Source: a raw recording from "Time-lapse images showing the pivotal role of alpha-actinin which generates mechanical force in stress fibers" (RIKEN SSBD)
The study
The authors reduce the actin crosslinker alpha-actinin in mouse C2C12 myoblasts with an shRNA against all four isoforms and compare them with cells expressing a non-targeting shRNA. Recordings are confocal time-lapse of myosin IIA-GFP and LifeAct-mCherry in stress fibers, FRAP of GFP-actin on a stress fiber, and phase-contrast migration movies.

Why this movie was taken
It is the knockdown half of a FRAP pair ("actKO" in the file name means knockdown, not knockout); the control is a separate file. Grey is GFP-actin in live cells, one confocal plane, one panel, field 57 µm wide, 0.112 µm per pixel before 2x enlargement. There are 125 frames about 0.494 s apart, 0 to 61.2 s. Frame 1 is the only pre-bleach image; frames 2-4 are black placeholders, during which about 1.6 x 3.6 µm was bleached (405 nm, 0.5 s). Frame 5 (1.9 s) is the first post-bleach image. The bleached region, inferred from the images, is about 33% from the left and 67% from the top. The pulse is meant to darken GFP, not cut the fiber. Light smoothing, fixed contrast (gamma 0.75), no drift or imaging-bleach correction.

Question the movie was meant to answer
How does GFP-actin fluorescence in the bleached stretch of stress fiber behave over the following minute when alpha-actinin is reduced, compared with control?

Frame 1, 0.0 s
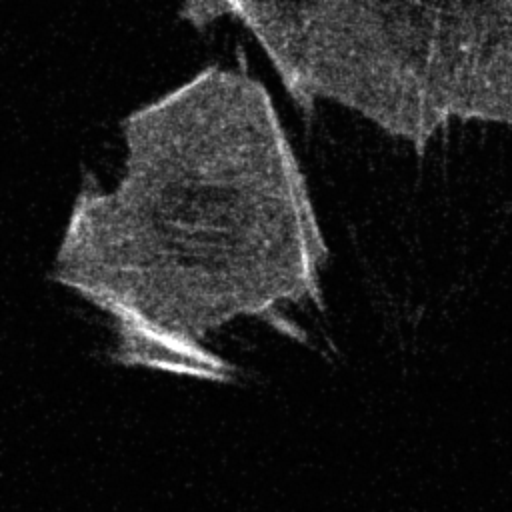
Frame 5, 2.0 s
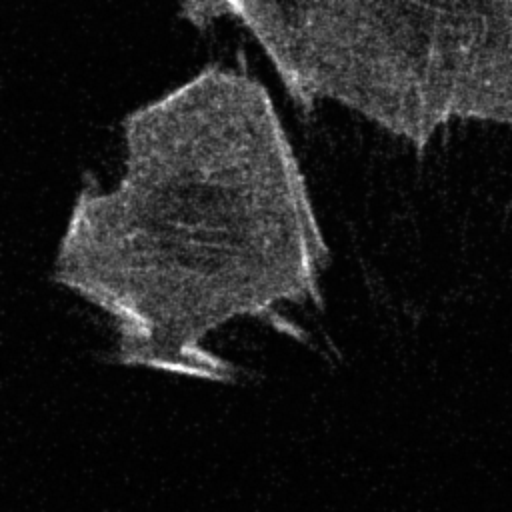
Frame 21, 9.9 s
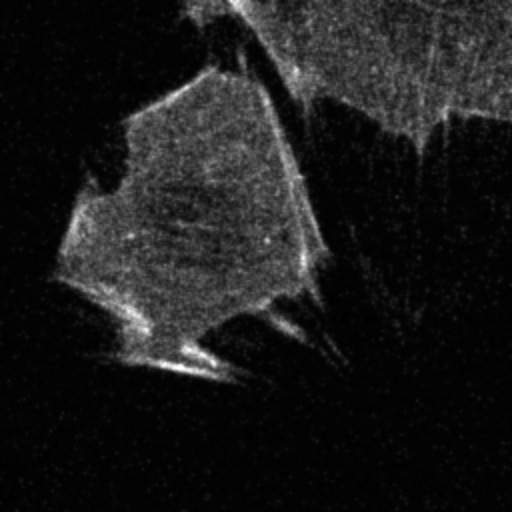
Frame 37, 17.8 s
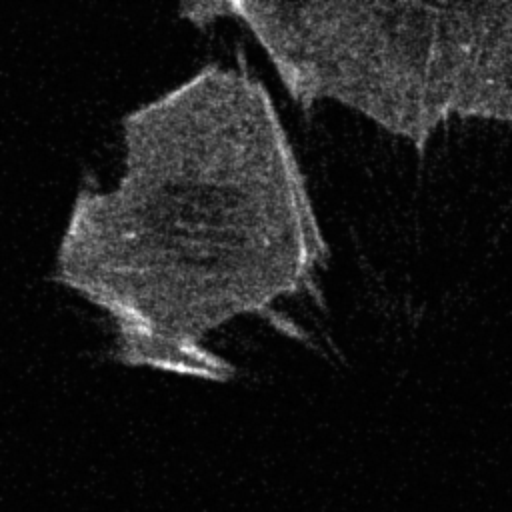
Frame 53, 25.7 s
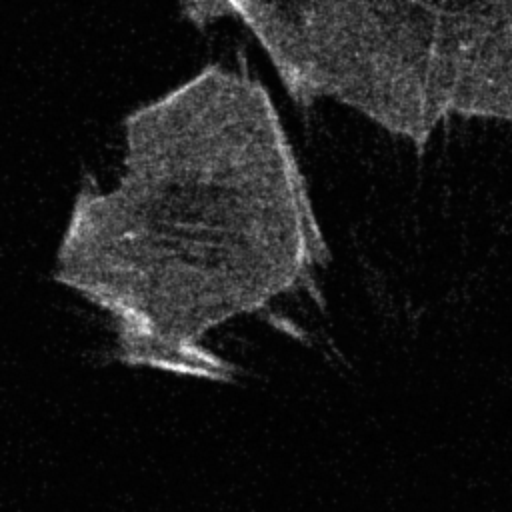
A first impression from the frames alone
The dense end of one side bundle loses its actin as it withdraws, rather than compacting. Seen: the dense end is sharp at 0-10 s, withdraws from the corner by about 4 µm (from the notes), splays near 40 s, and ends as a thin dim strand by 57-61 s. No matching brightening appears farther along the bundle. Known: a contracting bundle that conserves its actin should get denser. Inference: filaments leave or depolymerise at the end losing anchorage, so the bundle retracts by end disassembly as well as myosin pull. Weak crosslinking could favour this by letting filaments escape one by one. A change in focus could mimic part of it.

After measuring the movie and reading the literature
A stress fiber's end fades as it retracts
In one alpha-actinin-depleted cell, one actin cable drew back about 4.5 micrometres from a corner in a minute and lost roughly half of its visible actin signal instead of bunching up into a denser cable, but the movie cannot show whether the actin came apart or partly left the focal plane.

What cannot be tested comes first: there is no z-stack, adhesion marker, myosin marker or replicate, so lift-out, cause and any effect of alpha-actinin remain open. The event is 1 of 9 measured bundle ends in this cell and 0 of 8 in the single control cell.

At the lower right corner of this alpha-actinin-depleted myoblast, two actin bundles run side by side. The inner one ends in a dense plug of GFP-actin. Over the minute the plug moves away from the corner, parts from a thin strand beyond it, and fades to a dim, slightly fanned end.

The first reader's core observation holds. The tip withdraws about 4.5 µm, slowly for 20 s and then near 0.1 µm/s. Peak density halves. Integrated bundle signal ends at 0.33 to 0.56 of its start by four methods. A conserving contraction simulated on the same bundle left the total unchanged, so the measure would have seen compaction. One correction: the bundle just inward brightens from 42 to 59 before easing to 52, small beside the 72 units lost at the end.

Could projection or averaging produce it? Averaging 8-12 frames only blurs a tip moving at most about 0.6 µm per block. The single plane is the real weakness: actin leaving the plane looks like loss. Several regions lose 11-34% raw sharpness, although most of this follows dimming. Other bundles decline too, by 3-38%, so the loss beyond general decline lies anywhere from 10% to 66%. Against a general cause, the event's peak falls to 0.32 while the other 16 ends keep at least 0.73, and widening the window to 1.3 µm each side recovers nothing. I put net actin loss from the bundle at about 60% and lift-out at about 28%.

Seen: withdrawal with in-plane loss and a small inward gain. Untested: depolymerisation, severing or dispersal; anchorage loss as the trigger; weak crosslinking as a reason; the distant bleach pulse as a trigger.

Biologically this is ordinary. Non-contractile stress fiber regions disassemble in GFP-actin movies of U2OS cells, with cofilin on slack fibers (PMC4714978). The authors' review suggests that poorly crosslinked fibers would disassemble more when unloaded by cyclic stretch (PMC11347286). The probable source paper could not be opened, so whether it mentions this retraction is unknown. What is left as new is one measured actin budget of one retraction.

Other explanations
1. Local lift of the freed end out of the confocal plane (about 28% as main cause). For: widening tip, dimming, single plane, raw sharpness falling 11-34% in several regions. Against: cytoplasm -4% and brightness-normalised sharpness 0.83-1.45. Not excluded; only a z-stack decides.
2. Imaging bleaching or general bundle decline (about 5% as the sole cause; surely contributes). Other bundles lose 3-38%. Against as sole cause: the event's peak falls to 0.32, the other 16 measured ends keep 0.73 or more.
3. Lateral fanning with actin conserved (about 4%). Sigma rises, but signed wide sums give the same 0.43 at +-5 to +-12 px. Spread beyond that is not tested.
4. Myosin compaction with conserved actin (about 3%). Against: in silico control.
5. Bleach pulse as trigger. The bleached site is about 15 µm away on the same cell; one pre-bleach frame, so it cannot be judged. Concerns the trigger, not the loss.

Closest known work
NEAREST OPENED: PMC4714978 (Tojkander 2015, passages). Same: GFP-actin movies of non-contractile stress fiber regions disassembling, with cofilin-1 on them. Differs: U2OS dorsal fibers, no alpha-actinin knockdown, no actin budget of a retracting end in those passages. It also reports that relaxing a ventral fiber by ablation re-starts polymerisation at the adhesion, which is not what is seen here. Left as new: only a measured in-plane actin budget for one spontaneous retraction in one alpha-actinin-depleted myoblast.
PMC11347286 (authors' review, passages opened): predicts more disassembly of poorly crosslinked fibers under cyclic stretch; not this event.
PMC3257564 (Hayakawa 2011, not openable; known through): cofilin moves onto fibers when a stretched substrate is relaxed.
PMC9958379 (probable source paper, not openable).
PMC6139541 (Kemp and Brieher 2018, not openable; title only): alpha-actinin-4 permits turnover, opposite to the reader's idea.

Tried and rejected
Perpendicular strips with fixed lines failed on two control bundles and the nuclear fibers (negative or near-zero); ignored. Frame 1 was not used as baseline: one noisy, brighter frame, whose tip estimate (row 288) is unreliable. Whole-corner raw totals (1558 to 1104) were rejected because cytoplasm also left the corner. Drift (under 0.5 px whole-frame; the neighbour cell's region shows 2.35 px, consistent with its own edge moving), duplicate frames and saturation were rejected as causes. Gamma does not matter: the display-value total falls 285 to 120. My first draft called the sharpness fall modest and put the loss beyond general decline at 25-60%; the numbers give 11-34% and 10-66%, now stated.

